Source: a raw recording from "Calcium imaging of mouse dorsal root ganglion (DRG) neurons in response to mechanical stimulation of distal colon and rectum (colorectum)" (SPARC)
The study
The authors remove mouse colorectum with its spinal nerves and T12 to S1 dorsal root ganglia (DRG), keep them connected in warm Krebs solution, and image ganglion neurons while stimulating the colorectum mechanically (distension, mucosal shear) and then chemically.

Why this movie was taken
It is one of many recordings made to locate and characterise colorectal sensory neurons across ganglia; nobody chose it for what it shows. It films the S1 DRG of mouse 20200108 (male, 14.5 weeks, saline group). VGLUT2 sensory neurons express GCaMP6f (brighter when calcium rises); widefield. The file name indicates mucosal shear, fluid flow along the colorectal lining; onset times are not recorded. Only a small share of the neurons serve the colon. Top: fluorescence, reduced in size. Bottom: same field, aligned, each spot's rise over baseline relative to its surroundings (black none, white 5%), lightly smoothed; field-wide changes are hidden, and movement, focus shifts or debris can light it up. 172 frames, 0 to 39.9 s, one in 14 of 2400 kept, so brief events can be missed. Scale not recorded.

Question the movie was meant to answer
Does fluorescence change in any individual neurons of this ganglion during the recording, and if so where and when?

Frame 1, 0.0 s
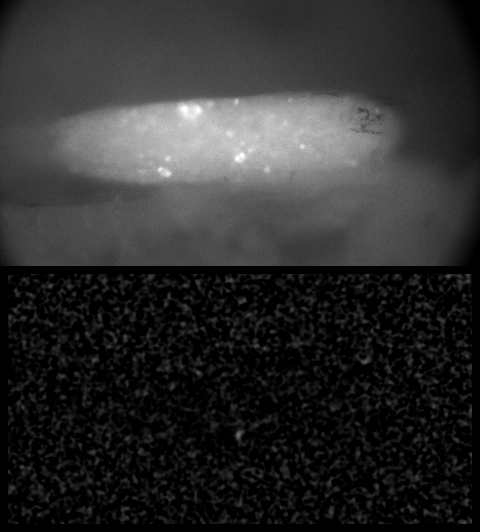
The S1 dorsal root ganglion houses the cell bodies of sensory neurons, each wrapped by satellite glia and sending one split axon both to the periphery and to the spinal cord. In mice, sacral and lower lumbar ganglia supply the colorectum largely through the pelvic nerve, although most of those somata lie in L6 and only about 8% in S1 (PMC6513768). Flow along the lining can deform mechanosensitive endings there; spikes then travel up the axon, and those that invade the soma open voltage-gated calcium channels. GCaMP6f in VGLUT2 neurons reports that calcium rise, climbing quickly and usually returning to baseline within 1 to 2 s in these somata (PMC6513768). Mucosal shear therefore asks which few somata, among many serving other tissues, receive colorectal input.

At the start, the ganglion appears almost quiet. Its spindle-shaped body glows diffusely, as expected from many overlapping, dimly labelled neurons, while a few single or clustered somata stand out. Their brightness alone does not show firing: it could reflect strong expression, raised resting calcium, poor health or autofluorescence. The relative-rise map holds mostly fine noise. A small, weak rise lies just below the brightest mid-ganglion cells; it could be calcium in a dim soma there or slight movement, and one time point cannot tell. A similar trace near the pigmented end, where pigment carries no reporter, is more likely movement. Whether shear has begun is unknown.

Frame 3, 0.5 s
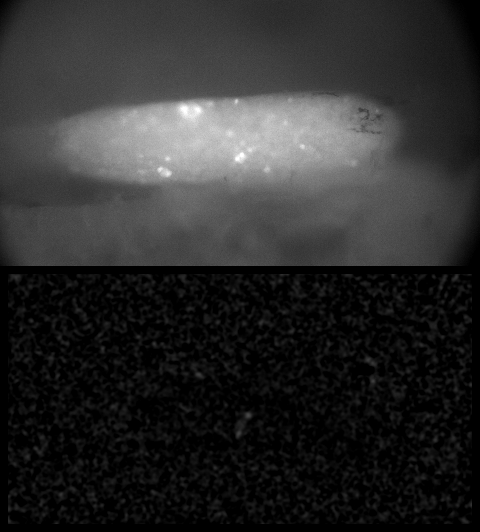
One small, dim soma beside the brightest mid-ganglion cell now shows a weak calcium rise, probably from a spike or two. The rise is a faint, compact spot that is half formed at 0.2 s and about twice as strong by 0.5 s, as expected when GCaMP6f follows a brief calcium entry. The tissue barely moves over this half second and the signal sits on one cell, so movement is a weak explanation, although a response this small needs repetition to be convincing.

The weak rise just below the brightest cells is fading at the same time, leaving a faint streak between the two. Calcium clearing from another dim soma would look like this, but the trace around the pigment fades too, so part of the change may be optical. The brightest somata keep roughly the same brightness and show no sign of new firing. So the ganglion is nearly silent, with perhaps one or two neurons discharging sparsely, either spontaneously or because flow has already begun.

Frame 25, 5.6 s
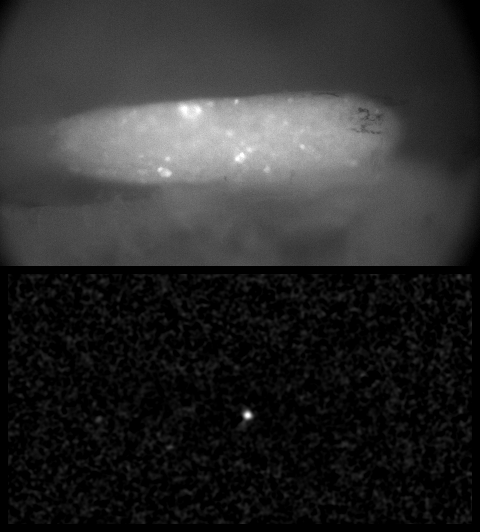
One neuron now gives the first strong calcium response: the small, dim soma beside the brightest cell of the mid-ganglion cluster. Its relative rise is weak from about 4.0 s, climbs steeply after 4.9 s and is near the top of the 5% scale by 5.6 s as a compact, round, cell-sized spot, and the soma itself brightens in the fluorescence view. A spike burst invading this soma and opening its calcium channels would explain so fast and local a rise, since the tissue holds still and neither the brighter neighbour nor the pigment changes with it.

The weak rise at 0.5 s sat on this same soma and faded over about a second, as GCaMP6f does after a few spikes, so it was probably sparse firing before the burst. A second dim soma, just below the brightest cells, also seems to flicker, with weak rises around 2.0 and 4.6 s that each last about a second. Selective activation fits colorectal input, but these scattered early events show that some background firing is possible, and shear onset is unknown. Decay over the next second or two would support brief firing; a lasting plateau would suggest continued firing.

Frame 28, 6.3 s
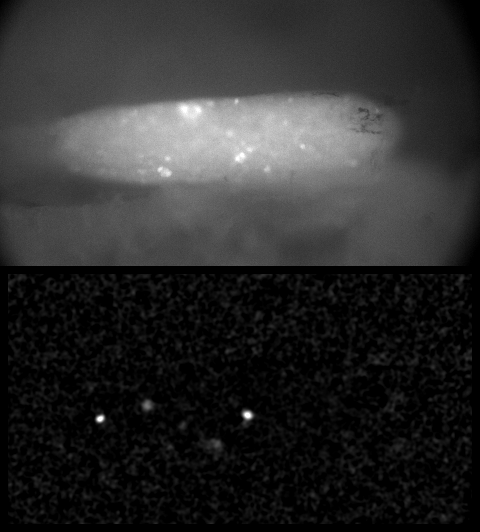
More neurons are now joining the first, so the ganglion has moved from one active cell to a small, scattered group. A soma toward the tapered end, away from the pigment, shows only a trace of relative rise at 5.6 s, then climbs to near the top of the scale by 6.1 s, as expected when repeated spikes build up somatic calcium. A broader, weaker rise appears at 6.1 s between this cell and the mid-ganglion cluster and strengthens by 6.3 s, probably a deeper, blurred neuron. A fainter patch near the ganglion's long edge is a less certain candidate.

The first neuron has not decayed, which favours continued firing over one brief burst, although the 5% ceiling could hide changes in its rate. Several somata starting within about a second suggests a shared input, plausibly shear onset. Conduction delays over a few centimetres are probably too short for this stagger; differing thresholds, or flow reaching their endings at different times, fit better.

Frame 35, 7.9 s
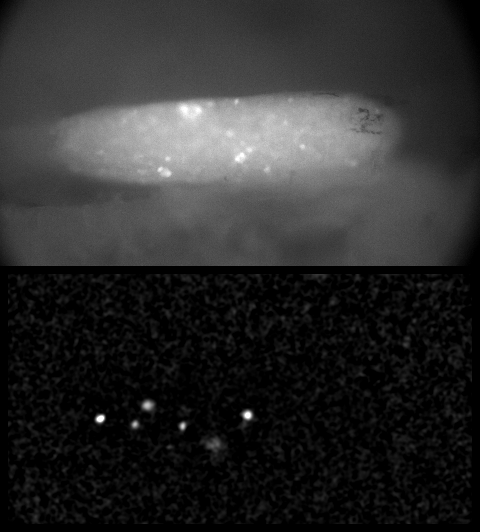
The ganglion is still recruiting neurons, and none of the early responders has switched off. Two more small somata join in the half running from mid-ganglion to the tapered end. One goes from barely detectable at 6.5 s to a clear, compact rise by 7.9 s; the other, only a trace at 6.3 s, strengthens mainly after 7.0 s. The blurred neuron between them and the ganglion's upper edge also keeps climbing. Such gradual rises suggest repeated spikes whose calcium adds up faster than it is cleared, rather than single bursts.

The first neuron has stayed high for over two seconds and the tapered-end cell for nearly two, longer than GCaMP6f should take to decay after brief firing. Continued, slowly adapting discharge probably maintains them, as expected if a stimulus is being held. The broad patch near the lower edge persists without growing or sharpening, so deep, out-of-focus neurons or tissue movement both remain possible. The brightest somata and the pigmented end show no response, which argues against general excitation of the ganglion.

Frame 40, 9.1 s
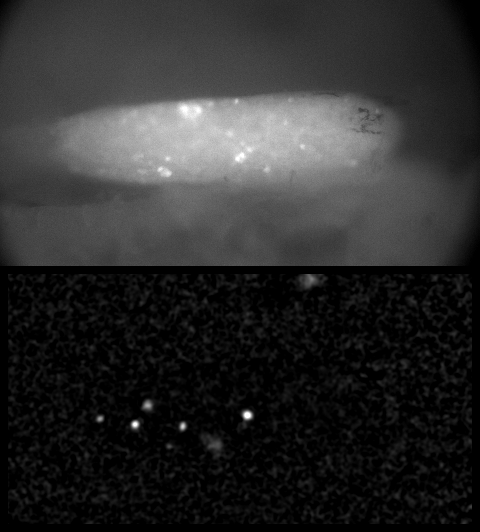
The active neurons are now diverging: one is shutting down while a near neighbour is still building up calcium. The tapered-end soma holds near the top of the scale until about 8.2 s, then falls steadily to a weak spot by 9.1 s and fades in the fluorescence view too. Calcium clearance after its firing stopped or slowed sharply would explain this, so the earlier idea of slowly adapting discharge now fits this cell less well. Its neighbour toward mid-ganglion strengthens to near the ceiling by about 8.6 s and stays there. Opposite changes so close together argue against a focus shift.

The first neuron remains high, so the stimulus, if there is one, may well be continuing, with the cells differing in adaptation or in when flow reaches their endings. The blurred neuron dims slightly and the broad patch stays weak. A new diffuse rise lies outside the ganglion, so it is probably drifting material or movement, not a neuron.

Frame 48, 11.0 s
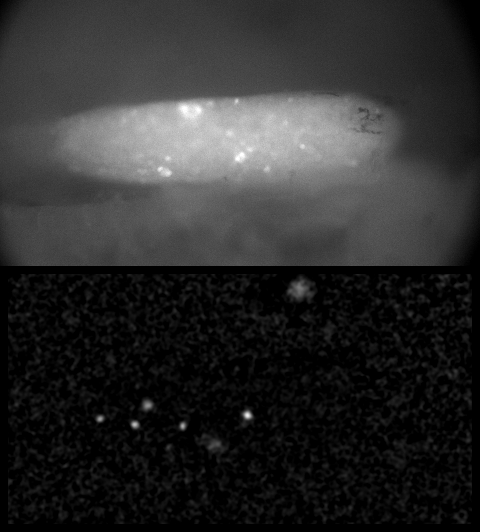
The tapered-end neuron has started firing again, so its fall by 9.1 s was a pause or slowing rather than the shutdown I described. Its relative rise is still weak at 9.3 s, brightens again by 9.8 to 10.3 s, then eases slightly by 11.0 s, as expected if a new train of spikes reloads somatic calcium. Its near neighbour does the reverse: it stays near the ceiling until about 9.8 s, drops over the next half second, then levels off at a lower but clear rise. That suggests a reduced firing rate, with clearance catching up, rather than silence.

The first neuron finally slips a little by 11.0 s, and the small soma nearer mid-ganglion also weakens after 10.3 s; both could be adapting. The blurred neuron holds. Out-of-step fluctuations suggest separate discharge patterns, perhaps from uneven flow across different endings, though shear timing remains unknown. No new neuron joins. The diffuse signal outside the ganglion keeps drifting, supporting moving material.

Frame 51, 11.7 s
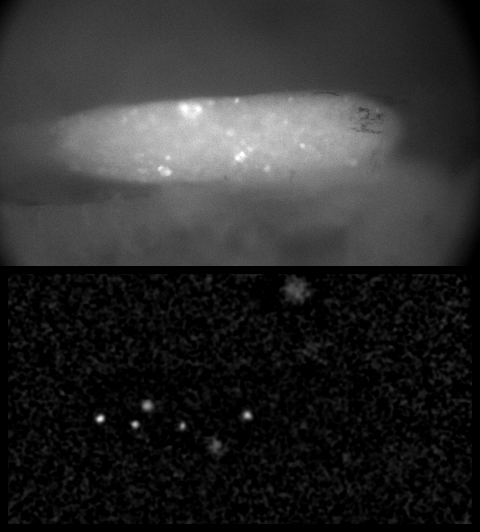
Several active neurons gain calcium together for a moment, while the first responder keeps losing it. The tapered-end cell climbs from 11.0 s to a peak near 11.4 s and is still high at 11.7 s, its third high phase after those ending around 8.2 s and 10.3 s. Repeated bursts separated by pauses or slower firing fit this better than steady discharge. Its near neighbour and the small soma nearer mid-ganglion also brighten slightly up to 11.4 s, then both drop by 11.7 s. A brief shared increase in drive would explain that, but the tissue begins a small shift just as these steps occur, so the weaker two are uncertain. The cells still do not follow a common rhythm over several seconds, as a single pulsing flow acting equally on all of them would require.

The first neuron declines gradually but stays clearly above baseline, strengthening the case for adaptation: probably fewer spikes per second, with calcium pumps and buffers gaining ground. The blurred neuron holds. The broad patch near the lower edge looks somewhat more compact, which slightly favours a deep neuron. No new soma joins.

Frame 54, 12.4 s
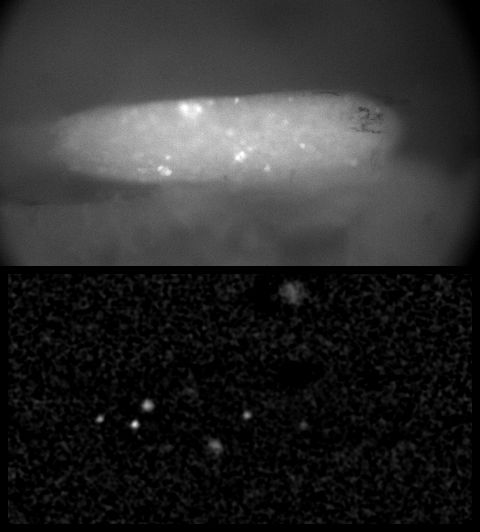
The active group is turning over: one neuron has gone quiet while a near neighbour regains some of its signal. The small soma nearer mid-ganglion falls from a clear rise at 11.7 s to a trace by 12.1 s and is lost in the noise by 12.4 s. A drop this fast matches GCaMP6f decay after spiking stops or nearly stops, so its earlier weakening was probably adaptation ending in silence or a long pause.

The tapered-end neuron stays high until 11.9 s, then drops by nearly half by 12.4 s, ending its third high phase. Its near neighbour recovers to a moderately strong rise by 12.1 to 12.4 s, still below its earlier peak, so their rhythms remain separate. The first neuron keeps losing calcium, consistent with slowing discharge, while the blurred neuron strengthens slightly. The broad patch near the lower edge persists.

A faint, roughly cell-sized spot emerges toward the pigmented half, below a bright soma there. It could be a late-recruited neuron, but it appears while the tissue itself shifts slightly, between about 11.2 and 12.1 s, so movement explains it at least as well.

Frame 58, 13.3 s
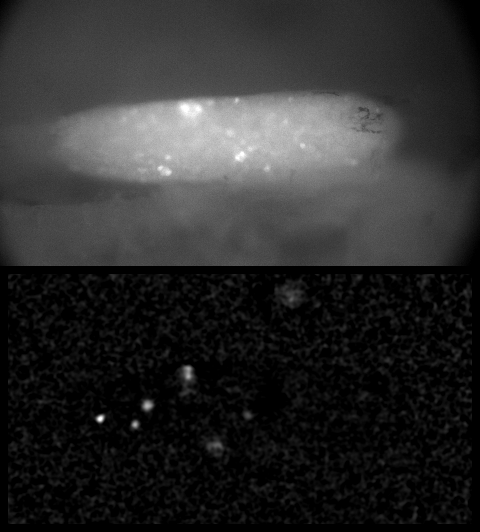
A new candidate is emerging in the large bright cluster at the ganglion's upper edge, where relative rise grows from a trace at 12.4 to 12.6 s to a strong signal by 13.3 s. Its steady growth over about 0.7 s fits calcium building up in one or two overlapping somata. Its elongated, two-lobed shape looks less like a single cell than the other responders do, but the tissue shift seen just before had finished by 12.1 s and the ganglion lies still while this signal grows, so movement explains it poorly. The change falls between the cluster's two brightest cells, which suggests a deeper soma partly hidden by them. Later decay would favour firing.

The tapered-end neuron enters a fourth high phase, nearing the ceiling by 12.8 s and holding there, while its near neighbour falls to a moderate level. This supports separate, intermittent discharge. The first neuron drops more steeply after 12.6 s and is weak by 13.3 s, so its long response is probably ending. The blurred neuron holds.

The faint spot toward the pigmented half fades after 12.6 s without growing, so it was not a convincing recruit.

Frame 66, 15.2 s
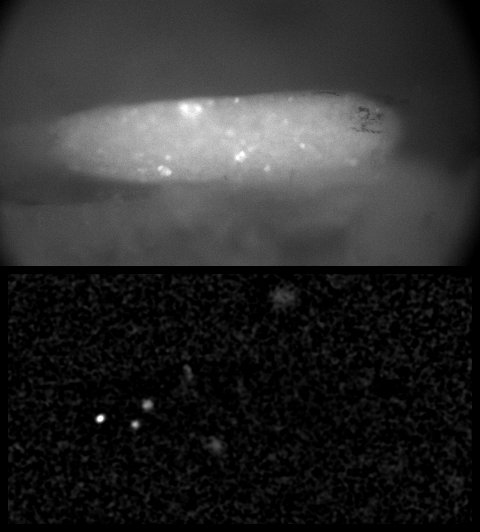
The first neuron has fallen silent, or nearly so, ending a response of about nine seconds. Its rise is down to a trace by 13.8 s, lingers at that level until about 14.9 s and is lost in the noise by 15.2 s. The long decline before this fits spike-frequency adaptation, with calcium clearance finally winning, although the end of a stimulus at its endings would look similar. A faint drifting shadow crosses this part of the ganglion from about 13.5 s, so a little residual firing could be masked. Continued activity in other cells argues against shear having stopped everywhere.

The tapered-end neuron stays near the ceiling throughout, making this phase at least as long as its first, so it probably now fires more steadily than in bursts. Its near neighbour strengthens around 14.2 to 14.5 s and then eases, while the blurred neuron slips only slightly.

The upper-edge candidate loses most of its signal between 13.5 and 15.2 s. That gradual decay, with the tissue still, fits calcium clearance in a partly hidden soma better than movement, although it narrows to a streak instead of rounding and remains less secure than the other responders. No new soma joins convincingly.

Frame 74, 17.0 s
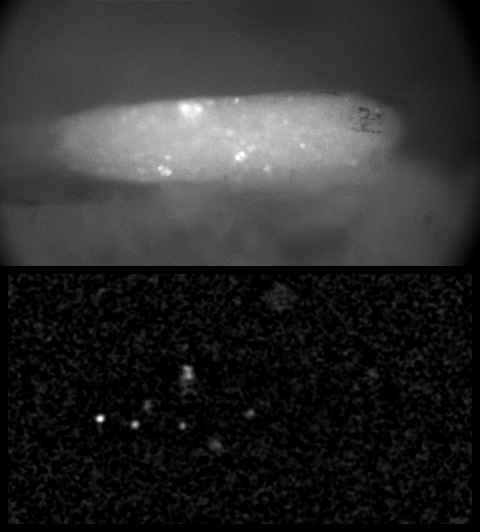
Two neurons that had gone quiet are firing again, so the first neuron's silence was a pause rather than the end of its activity. The first neuron, beside the brightest mid-ganglion cell, and the small soma that quieted around 12.4 s both reappear between 15.4 and 15.9 s. Restarting within the same half second hints at a shared trigger, perhaps renewed flow over their endings, though coincidence is possible. The first neuron's rise is weaker than in its long response and eases after 16.3 s, suggesting fewer spikes, perhaps because it has not fully recovered from adaptation, while the small soma keeps building slowly.

The blurred neuron has been losing signal since about 14.9 s and drops further after 16.3 s, to less than half its level of two seconds earlier, so its firing has probably slowed. The tapered-end neuron and its near neighbour stay active.

The upper-edge candidate fades, then returns strongly between 16.1 and 16.8 s in the same place, with no tissue shift to explain it. A second rise at one site favours firing of real somata there, although the signal is still two-lobed rather than round.

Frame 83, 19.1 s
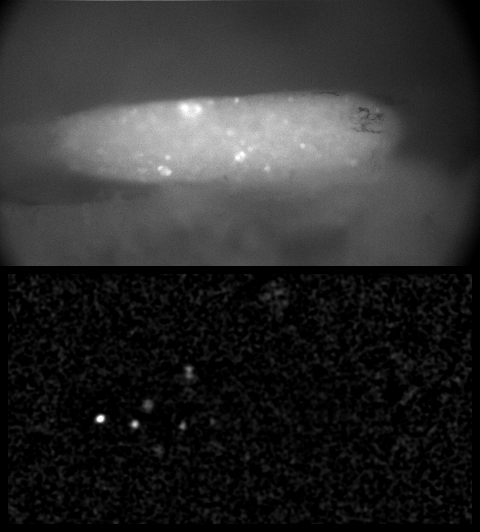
The two neurons that restarted together have now parted, which weakens my suggestion of a shared trigger. The first neuron fades to a trace by 17.7 s and is lost in the noise by 18.2 s, so its second response lasted only about two seconds. Meanwhile the small soma nearer mid-ganglion strengthens sharply by 17.7 s, holds until 18.4 s, then decays to a weaker spot by 19.1 s, as expected from a burst lasting about a second followed by calcium clearance.

The tapered-end neuron dips between 17.5 and 18.0 s, just as that burst appears and its near neighbour peaks, then reloads to the ceiling by 19.1 s. Its calcium never approaches baseline, so its firing probably slowed rather than stopped. The blurred neuron partly recovers by 18.2 s, then weakens again.

The broad lower-edge patch dims to a third of its strength without ever sharpening, as a deep, blurred neuron losing calcium might. A separate, fainter patch emerges along the same edge nearer the tapered end from about 18.5 s; it is too diffuse to call a soma. The upper-edge candidate weakens slowly over about two seconds, compatible with falling discharge in a partly hidden cell.

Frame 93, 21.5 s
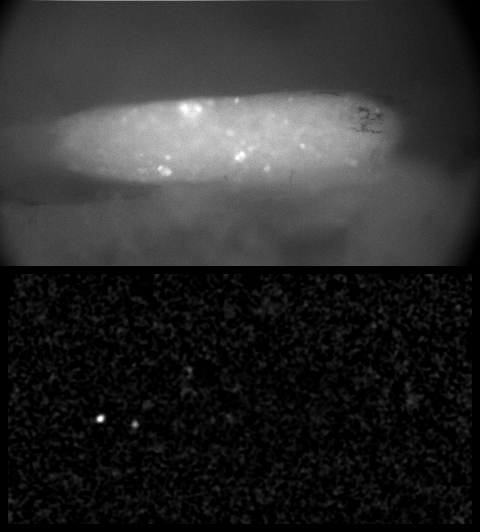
The active group has shrunk to two clearly responding neurons: the tapered-end cell and, more weakly, its near neighbour. The tapered-end soma stays at or near the ceiling throughout, so its firing is probably sustained, while its neighbour holds a moderate rise and slips slightly.

The small soma nearer mid-ganglion first reloads, brightening from 19.6 to 20.3 s, so its burst was followed by a second one rather than simple clearance. It then weakens by 20.8 s and is lost in the noise by 21.5 s, as expected once spiking stops. The blurred neuron fades, partly recovers around 20.8 s, then drops to a weak trace. The first neuron remains silent. A new, faint, compact rise emerges slowly after about 20 s near the brightest mid-ganglion cell, but on the side opposite the first neuron, so if it grows it will be a different cell.

The near-joint declines could reflect weakening flow over some endings or adaptation, but the tapered-end cell shows that drive has not ended everywhere. The upper-edge candidate fades gradually. The newer lower-edge patch, nearer the tapered end than the first one, stays weak and diffuse to 21.5 s, so it could be a deep neuron but is not a clear responder.

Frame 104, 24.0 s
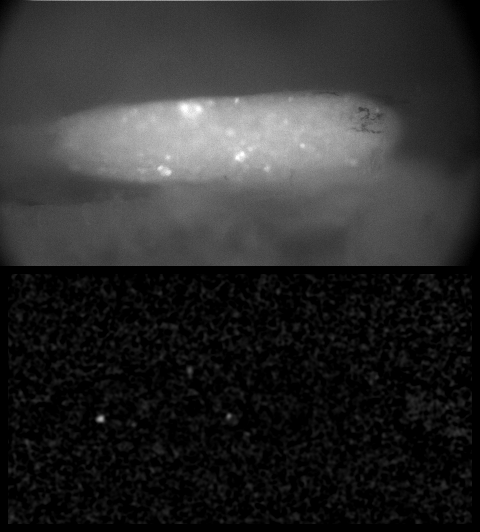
A late-recruited neuron is now firing, while the two cells that had stayed active both lose calcium. It lies beside the brightest mid-ganglion cell, on the side toward the tapered end, about two cell widths from the first neuron, which stays silent. The faint rise that began around 20 s becomes a small, compact spot by 22.2 to 22.4 s and keeps strengthening slowly to 24.0 s. So gradual and weak a climb suggests sparse spiking whose calcium adds up slightly faster than it is cleared, perhaps from an ending with a higher threshold or one reached late, or from spontaneous discharge.

The tapered-end neuron stays near the ceiling until 21.9 s, then falls to half that by 22.4 s and settles there, with a slight recovery by 24.0 s. Slower firing, rather than silence, would explain that. Its near neighbour keeps its moderate rise through 22.4 s but is almost lost by 22.9 s, with only a brief, weak return around 23.2 s, so its spiking has probably nearly stopped. The blurred neuron rises weakly around 22.4 s, then fades.

These uneven changes still argue against a single switch-off of the stimulus. The upper-edge signal is down to a weak streak, and the diffuse glow by the pigmented end is unconvincing as firing.

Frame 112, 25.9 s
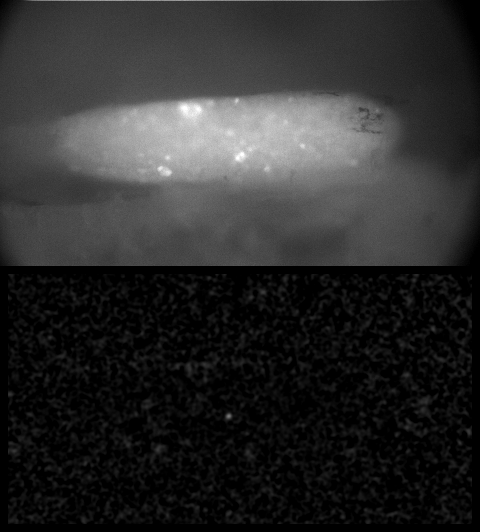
The tapered-end neuron, the most persistent responder so far, now goes quiet, leaving the late-recruited neuron as the only clearly active cell. The tapered-end soma holds a moderate rise until 24.3 s, drops to a weak spot by 24.7 s and is lost in the noise by about 25.4 s. Decay over about a second fits calcium clearance after spiking stops or nearly stops. This is its first return to baseline since about 6 s, but its earlier recoveries mean it could be another pause.

The late neuron keeps a small, compact rise and strengthens slightly by 25.7 to 25.9 s, so its sparse firing continues. The blurred neuron rises weakly around 25.2 s and fades again, probably a few spikes at most. The near neighbour of the tapered-end cell makes one weak return around 24.4 s and is silent by 25.2 s.

The first neuron and most other responders are now silent, which fits weakening or ended flow plus adaptation, with residual firing in one cell. The weak lower-edge patch nearer the tapered end lingers without forming a soma, while the upper-edge streak and the glow by the pigmented end fade.

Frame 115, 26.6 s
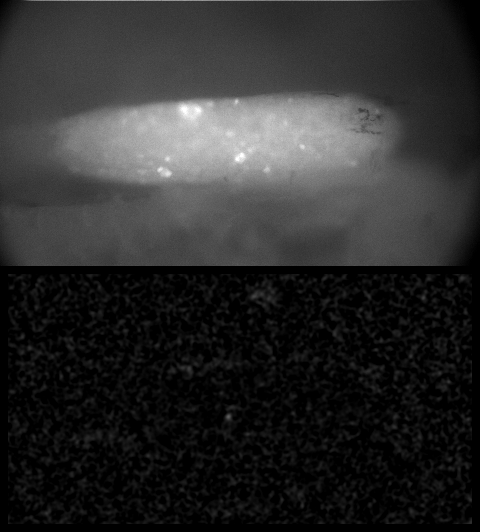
The late-recruited neuron stays active, with only a slight dip, so the last clearly active cell is still firing. Its compact rise weakens by about a fifth between 25.9 and 26.6 s, about as much as it has wavered before. A few spikes more or fewer would be enough, and the ganglion also shifts slightly between 25.9 and 26.1 s, so even this small change need not be neural. The cell has now held a clear response for over four seconds.

The tapered-end neuron stays at baseline, now for about a second, and neither its near neighbour nor the first neuron nor the small soma nearer mid-ganglion restarts. The blurred neuron's last weak rise fades. This continued quiet slightly strengthens the case for weaker drive or adaptation across the group, though shear timing is still unknown.

The weak lower-edge patch disappears over the same few tenths of a second as the tissue shift, so movement may have contributed to it. A diffuse rise that grows after 25.9 s lies outside the ganglion, where there are no somata, so it is probably moving fluid or debris. No new neuron joins.

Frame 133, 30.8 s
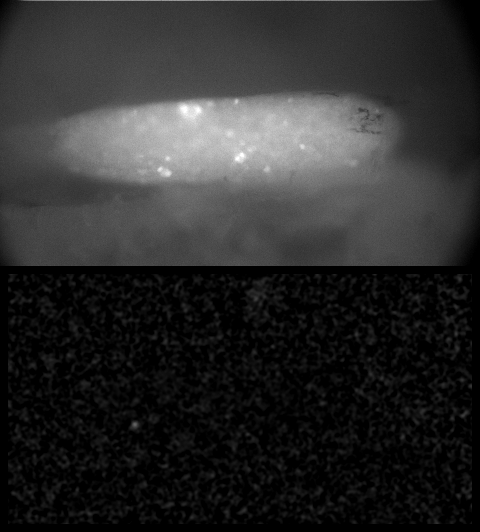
The activity has passed from one neuron to another: the late-recruited neuron goes quiet just as the tapered-end neuron's near neighbour restarts. The late neuron's dip at 26.6 s was only a lull, because its soma regains a small, compact rise by 27.8 s and keeps it through 29.9 s. It then loses more than half of that rise by 30.6 s and is nearly in the noise at 30.8 s, as expected when spiking stops and calcium is cleared. Its response thus lasted about eight seconds as a clear spot, weak but unusually even, which fits sparse spiking that kept topping up somatic calcium.

The near neighbour's rise is first detectable at 30.1 s and grows at each step to a round, cell-sized spot by 30.8 s. A new spike train after roughly five silent seconds would explain it. Opposite changes in the two cells weaken the idea that drive was simply ending across the group. The tapered-end neuron, the first neuron and the other responders stay silent.

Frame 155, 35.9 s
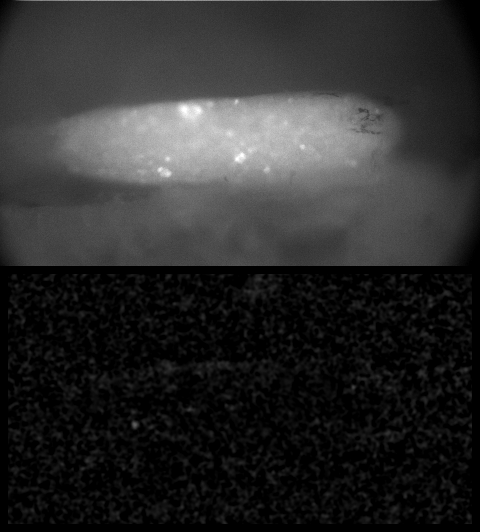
The near neighbour of the tapered-end cell is confirmed as firing again: its weak rise at 30.8 s grows into a compact signal near the ceiling by about 32 s and stays strong through 33.6 s. Spikes must have kept adding somatic calcium for at least two seconds, so its silence from about 25 s was a pause. By 34.5 s the signal drops back to the level of 30.8 s, and after a brief partial recovery at 34.8 s it is almost lost at 35.5 s. It then climbs again by 35.9 s, so the cell has not stopped but fires in shorter, weaker bouts with near-silent gaps. This strong-then-weaker profile fits adaptation, or weaker flow over its ending.

The tapered-end neuron, the first neuron and the blurred neuron stay silent, and the late-recruited neuron fades fully by about 32 s. A neuron able to fire this hard so late could be receiving renewed shear, but with no partners joining, intrinsic or spontaneous bursting is equally possible. A faint band along the ganglion's upper edge from 34.3 s traces the tissue border, so it is probably slight movement, as are the flickering arcs below it.

